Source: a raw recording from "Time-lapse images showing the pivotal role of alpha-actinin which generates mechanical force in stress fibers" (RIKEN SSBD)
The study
The authors reduce the actin crosslinker alpha-actinin in mouse C2C12 myoblasts with an shRNA against all four isoforms and compare them with cells expressing a non-targeting shRNA. Recordings are confocal time-lapse of myosin IIA-GFP and LifeAct-mCherry in stress fibers, FRAP of GFP-actin on a stress fiber, and phase-contrast migration movies.

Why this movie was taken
It is the knockdown half of a FRAP pair ("actKO" in the file name means knockdown, not knockout); the control is a separate file. Grey is GFP-actin in live cells, one confocal plane, one panel, field 57 µm wide, 0.112 µm per pixel before 2x enlargement. There are 125 frames about 0.494 s apart, 0 to 61.2 s. Frame 1 is the only pre-bleach image; frames 2-4 are black placeholders, during which about 1.6 x 3.6 µm was bleached (405 nm, 0.5 s). Frame 5 (1.9 s) is the first post-bleach image. The bleached region, inferred from the images, is about 33% from the left and 67% from the top. The pulse is meant to darken GFP, not cut the fiber. Light smoothing, fixed contrast (gamma 0.75), no drift or imaging-bleach correction.

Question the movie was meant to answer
How does GFP-actin fluorescence in the bleached stretch of stress fiber behave over the following minute when alpha-actinin is reduced, compared with control?

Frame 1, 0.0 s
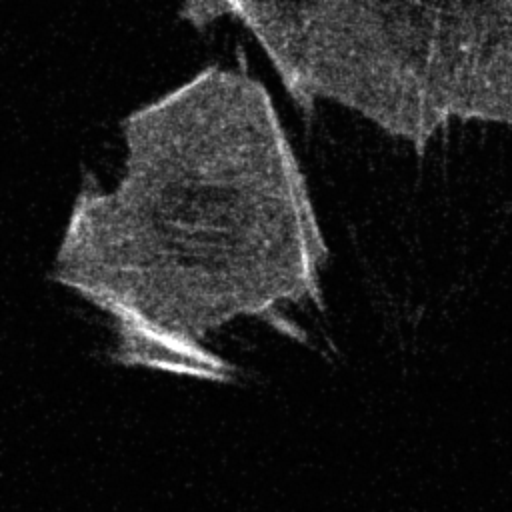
This knockdown myoblast keeps its densest GFP-actin in a few thick bundles along its margins, with a second cell beside it. The concave edges slung between protruding corners suggest a cell under tension, its cortical actin pulled into arcs between anchored points. Stress fibers are bundles of actin filaments that myosin II pulls on, normally crosslinked by alpha-actinin and tied to the substrate through focal adhesions. They are steady in form but not in content, because subunits and filaments exchange with a cytosolic pool of actin monomer and short filaments, probably the source of much of the diffuse haze across the cell body.

Only GFP-actin is labelled, so myosin, adhesions and the remaining alpha-actinin are unseen. Inside the cell only faint, thin parallel fibers run through the central region; that sparseness could reflect weak crosslinking, but one confocal plane and one cell cannot establish it.

The bleach will fall on the thick bundle along the lower margin, which is intact and continuous before the pulse. Returning signal would report replacement of bleached actin by diffusion, subunit turnover or filament movement along the bundle. Losing crosslinks might loosen filaments and speed exchange, but a mechanically weakened fiber could also slide or break, which would not be turnover.

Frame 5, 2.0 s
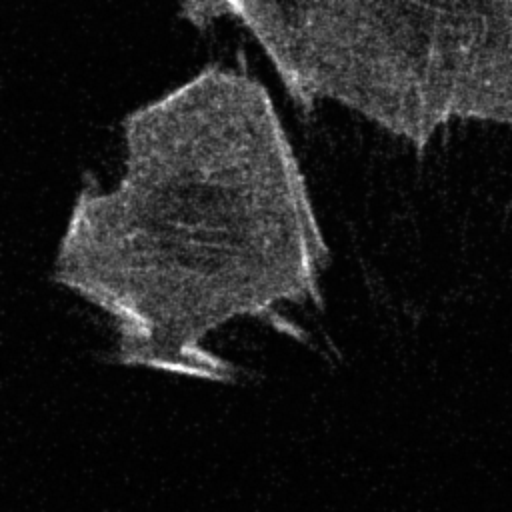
The pulse has destroyed the fluorescence of the actin in a stretch of the lower marginal bundle about 4 µm long, but the fiber itself has probably not been cut. The two bright remnants still lie on the line of the original fiber, and the gap is about the size of the bleached area. No recoil is evident, although a small early retraction could be hidden in the unseen 2 s.

The bleached stretch is not black: it holds roughly 70% of the signal of the nearby cytoplasm. GFP-actin monomer and short filaments diffuse quickly across a few micrometres, so this pool has probably flowed back in large part since the pulse, though not yet completely; the remaining shortfall may include bleached cortical actin within the haze. Most of the missing signal is actin held in bundled filaments, which must exchange subunits, be replaced or slide before it returns. The remnants keep crisp ends, so neither has visibly advanced into the gap, and the neighbouring parallel bundle remains continuous.

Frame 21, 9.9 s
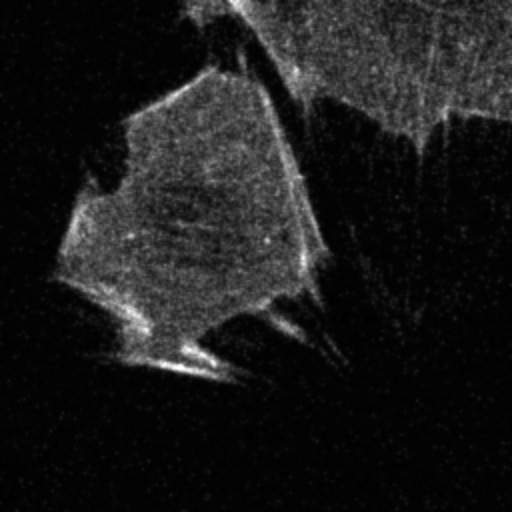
The mobile actin in the bleached stretch has finished refilling by about 8 to 10 s, while the filament-bound actin has barely begun to be replaced. The gap has climbed from below the level of the surrounding cytoplasm to match it, but no continuous bundle stands out across it. Monomer can cross this distance many times in that period, so delivery is probably not limiting; exchange at the filaments, or release of bleached ones, more likely is. Reduced crosslinking has therefore not let most of this bundle's actin exchange within seconds, although speed relative to control cannot be judged here.

Both remnants hold their ends in place to within about 0.1 µm, so unbleached filaments are not sliding in appreciably. This also strengthens the case against a cut: severed stress fibers in other cells often recoil by micrometres within seconds, though low tension or firm anchorage could hide that.

Elsewhere the cell has begun to move. At the far corner, where a side bundle meets the lower edge, the margin has drawn in by about 0.5 µm since the pulse. Two small actin spots in the cell body stay put and grow brighter against the haze. They may be local actin assemblies, such as endocytic patches, but focus changes could contribute.

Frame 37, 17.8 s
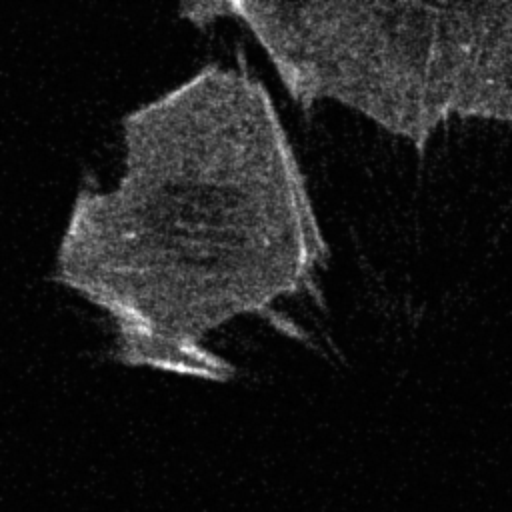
New fluorescent actin is starting to appear in the bleached stretch of the marginal bundle about 16 s after the pulse, although most of its filament actin is still dark. The gap has risen to about a third above cytoplasmic level, more than refilling by the mobile pool explains, and the excess lies along the old bundle. Roughly a tenth of the lost bundle signal is back. The facing ends of the remnants keep their places, so subunit or filament exchange along the stretch is likelier than sliding, and a cut that releases tension remains unlikely.

The retraction at the far corner continues. The margin has drawn in by roughly another 0.5 µm and become more rounded, while thin actin fibers outside it stay where they were. This looks like a local retraction that leaves anchored retraction fibers behind, probably pulled by actomyosin tension; adhesion release is a guess. It lies more than 10 µm from the bleached site, but it became evident within seconds of the pulse, so a link cannot be excluded. The central fibers keep their places. Of the two actin spots, the one farther from this corner keeps brightening and the nearer one dims slightly, so each is changing on its own.

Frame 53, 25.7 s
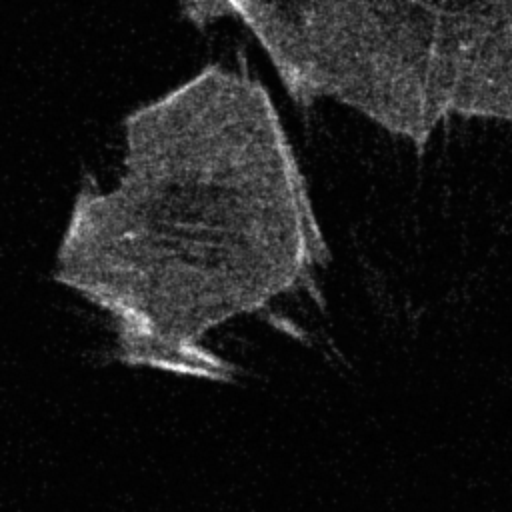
The bleached stretch of the marginal bundle keeps regaining actin slowly, with roughly a seventh of its lost bundle signal back about 24 s after the pulse. The gap now stands about half as bright again as the cytoplasm, and the facing ends of both remnants hold position. Part of the bound actin therefore exchanges over tens of seconds, while most turns over more slowly despite the knockdown. The thin central fibers also keep their places, with no visible breakage or sliding.

The retraction at the far corner continues slowly. The margin and the end of the inner side bundle have moved inward by roughly another 0.5 µm, while the actin-rich streak outside stays put and its connection to the edge has thinned. That streak is therefore probably anchored to the substrate, and the cell edge is pulling away from it; actomyosin tension remains the likeliest cause, though myosin is unseen. The small actin spot nearest this corner has faded, either by disassembly or by leaving the focal plane.

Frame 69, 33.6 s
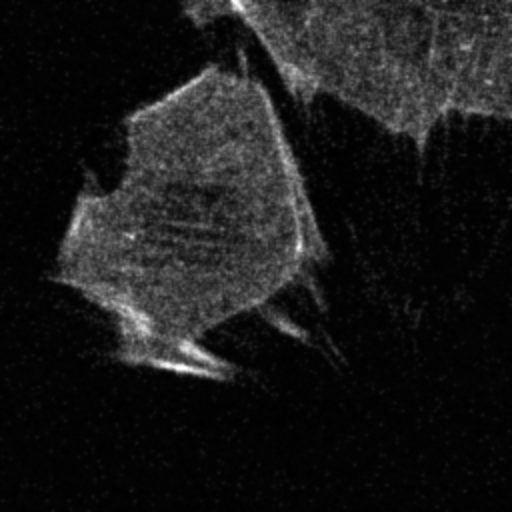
About 32 s after the pulse, the bleached stretch of the marginal bundle has gained only a little more labelled actin. The gap remains about half as bright again as the cytoplasm and the facing ends of both remnants hold position within about 0.3 µm. The quicker part of the exchange has slowed, which suggests a small pool that turns over in tens of seconds beside a larger one that turns over more slowly. How this compares with control remains open.

At the far corner, the inner side bundle keeps shortening: its dense end creeps inward by roughly 0.5 to 1 µm, and the adjacent margin flattens as it draws in. This slow creep fits a tensioned edge giving way gradually rather than a bundle snapping, probably under myosin pull. The actin-rich streak outside keeps its place, supporting substrate anchorage. A faint bridge still joins it to the margin, so the thinning noted earlier did not lead to detachment. The thin central fibers and the remaining actin spot stay put, so this remodelling is local.

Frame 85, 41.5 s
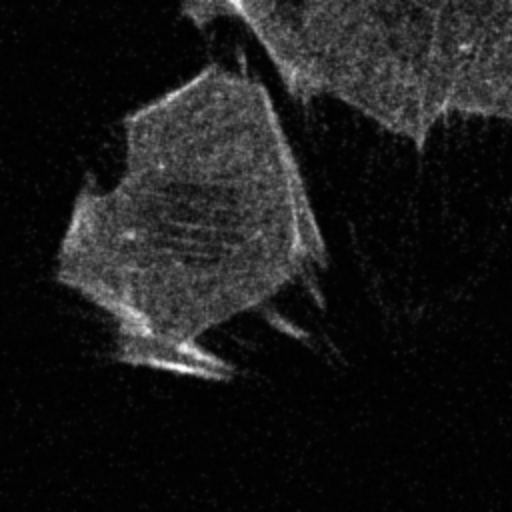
About 40 s after the pulse, roughly a fifth of the lost bundle signal has returned to the bleached stretch, as a faint band along the line of the old bundle. The remnants' facing ends stay within about 0.3 µm of their first positions, so exchange along the stretch is likelier than sliding, and most bound actin is still unreplaced.

The far corner keeps yielding, but more slowly. The margin draws in by roughly another 0.3 µm, and the inner side bundle's compact, dense end gives way to a more diffuse, slightly splayed one. Its filaments may be loosening where the bundle is losing anchorage, but a change in focus could look similar. The outside streak stays put while its link to the edge has faded further, consistent with continued retraction from an anchored site.

New actin spots appear near the central fibers. One persists for at least 4 s and others fade sooner, as expected of short-lived actin patches, possibly endocytic. The central fibers keep their places, so their changing contrast probably reflects focus rather than remodelling.

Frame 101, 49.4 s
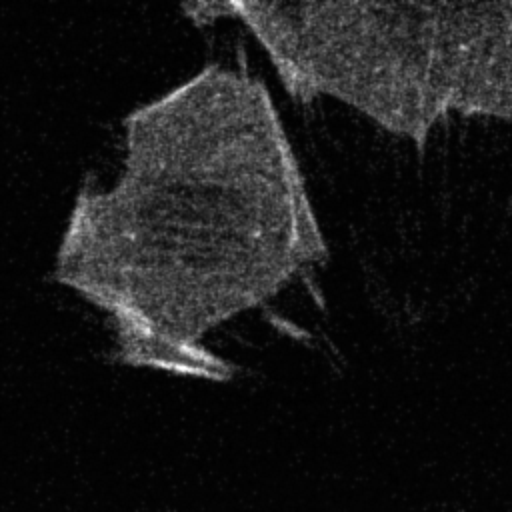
Labelled actin continues to build up slowly in the bleached stretch of the marginal bundle about 47 s after the pulse. The gap is now about three quarters brighter than the cytoplasm and somewhat over a fifth of the lost bundle signal is back, while the facing remnant ends stay nearly in place. Much of its bound actin therefore still exchanges slowly, or is released slowly, even with reduced crosslinking; the comparison with control is still needed.

The far corner continues to give way. The inner side bundle loses most of its splayed end, leaving a narrower tip, while the margin between the two side bundles draws in by up to about 1 µm. The loosened filaments may have disassembled or been gathered into the retracting edge, though focus could contribute. The actin streaks outside hold their distal ends, as expected of substrate-anchored retraction fibers.

Beside the central fibers, an elongated actin patch becomes a compact spot that stays nearly in place for several seconds. Local assembly or compaction is plausible, but its identity is unknown.

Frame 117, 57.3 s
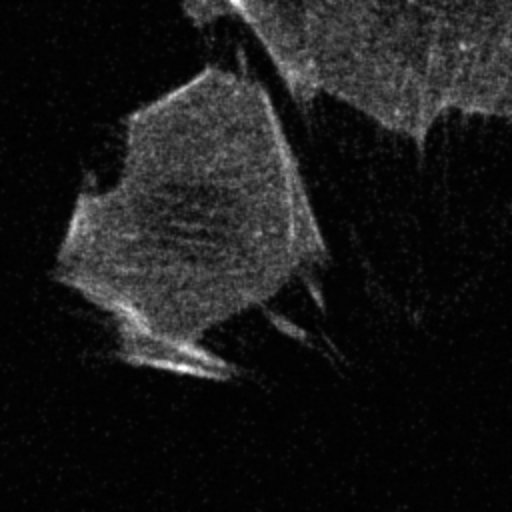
The bleached stretch of the marginal bundle now carries a faint band of labelled actin across the gap about 55 s after the pulse. The band has built up gradually over the preceding seconds, and the stretch is almost twice as bright as the cytoplasm, with about a quarter of the lost bundle signal back. The neighbouring parallel bundle has dimmed a little over the same time, so better focus or brighter imaging does not explain it. Neither remnant shows the steady advance expected of sliding, so slow incorporation of unbleached actin is the likelier source.

Retraction at the far corner has nearly paused. The margin moves little, while the inner side bundle's tip becomes thinner and dimmer, perhaps because filaments continue to leave it, though focus may contribute. A thin strand links the outside streak to the margin in this frame but is hardly visible a second earlier or later, so its flicker says little about attachment. The central fibers hold position, and nearby actin spots only flicker.

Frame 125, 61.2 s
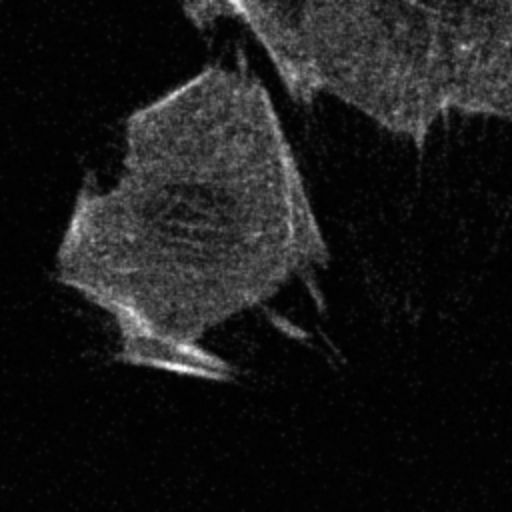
The bleached stretch of the marginal bundle ends the minute with up to about a quarter of its lost filament signal restored and most of its bound actin still dark. The faint band across the gap persists, nearly twice as bright as the cytoplasm, between two remnants whose ends have stayed within about 0.3 µm. It has recovered by a similar fraction of its original brightness along its whole length, which fits exchange along the filaments better than sliding in from the ends. In other cells the actin of stress fibers also recovers uniformly, with a time constant of about 5 min [PMC9639824], so an incomplete return within a minute is not unusual; whether alpha-actinin loss alters it needs the control.

The far corner stays nearly still. The outside streaks keep their distal ends, while the link to the margin is faint, too variable from moment to moment to mean detachment.

The thin central fibers persist within a dimmer zone, probably where the nucleus displaces GFP-actin-rich cytoplasm. Fibers elsewhere may be masked by haze, so their apparent sparseness is weak evidence for poor crosslinking.

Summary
A stress fiber holds its shape while its actin exchanges with a mobile cytoplasmic pool. Myosin (unseen here) normally tensions it, alpha-actinin crosslinks it and adhesions anchor it. At 0 s this knockdown myoblast has thick actin bundles along its margins and only thin fibers visible centrally. By 2.0 s the pulse has darkened about 4 µm of the lower marginal bundle to about 70% of cytoplasmic level. The gap matches the cytoplasm by about 8 to 10 s, mostly as mobile actin refills. From then on a faint band re-forms along the old bundle, reaching nearly twice cytoplasmic level at 61.2 s. The remnants' ends stay within about 0.3 µm, and each part of the gap regains a similar fraction, so slow exchange along the filaments is likelier than sliding, and no recoil is evident.

The opposite corner remodels meanwhile. Its margin draws in by nearly 3 µm, at about 0.07 µm/s until about 34 s, then more slowly, and nearly stops after 49.4 s. The dense end of the inner side bundle withdraws about 4 µm, thins and swings inward by about 1 µm. Actin streaks left outside keep their distal ends, as anchored retraction fibers would. Actomyosin pull with local loss of anchorage is the likely cause.

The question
GFP-actin in the bleached stretch recovers slowly and partly. Relative to nearby cytoplasm it goes from about 0.7 at 2.0 s to 1.0 at 9.9 s, 1.5 at 33.6 s and 1.9 at 61.2 s; before the pulse it was above 4. Roughly a third of all the signal lost returns, and up to about a quarter of the bundle's own signal above the haze; both are somewhat overestimated because the brightest parts of the intact bundle are clipped. The early part has a half-time of about 15 to 20 s and the signal is still creeping up at the end, so most filament-bound actin exchanges over longer than a minute.

The control fiber, treated the same way, also fails to recover fully: about a quarter of the lost signal returns, but mostly as haze, and only about 5% of the fiber's signal above the haze is back at 61 s. The knockdown fiber therefore regained more filament actin, in the direction expected if fewer crosslinks speed exchange. This is one fiber per condition, and the bundles differ in thickness and position, so the pair suggests the effect but cannot establish it.

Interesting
1. The inner side bundle shortens by about 4 µm while its outer part loses most of its actin signal (0, 33.6, 61.2 s), without a matching gain farther along. It may disassemble as it retracts, rather than just contract. The shortening is clear, but disassembly is uncertain because focus could contribute. Z-stacks with myosin IIA and paxillin markers, with and without blebbistatin, would test this.

2. The retraction is already under way within a few seconds of the pulse, on a margin continuous with the bleached bundle. It may be spontaneous, but with one pre-bleach frame a light or mechanical trigger cannot be excluded, and the timing leaves me undecided. Longer pre-bleach recordings and mock bleaches outside the cell would help.

3. An actin spot near one end of the central fibers, on the side away from the retracting corner, stays at one place from 2.0 to 61.2 s, brightening until about 30 s and then fading. It is probably one long-lived actin structure, such as a podosome-like core or adhesion, though repeated endocytosis at one site is possible. Persistence is clear; identity is not. Clathrin, cortactin and vinculin markers could distinguish these.

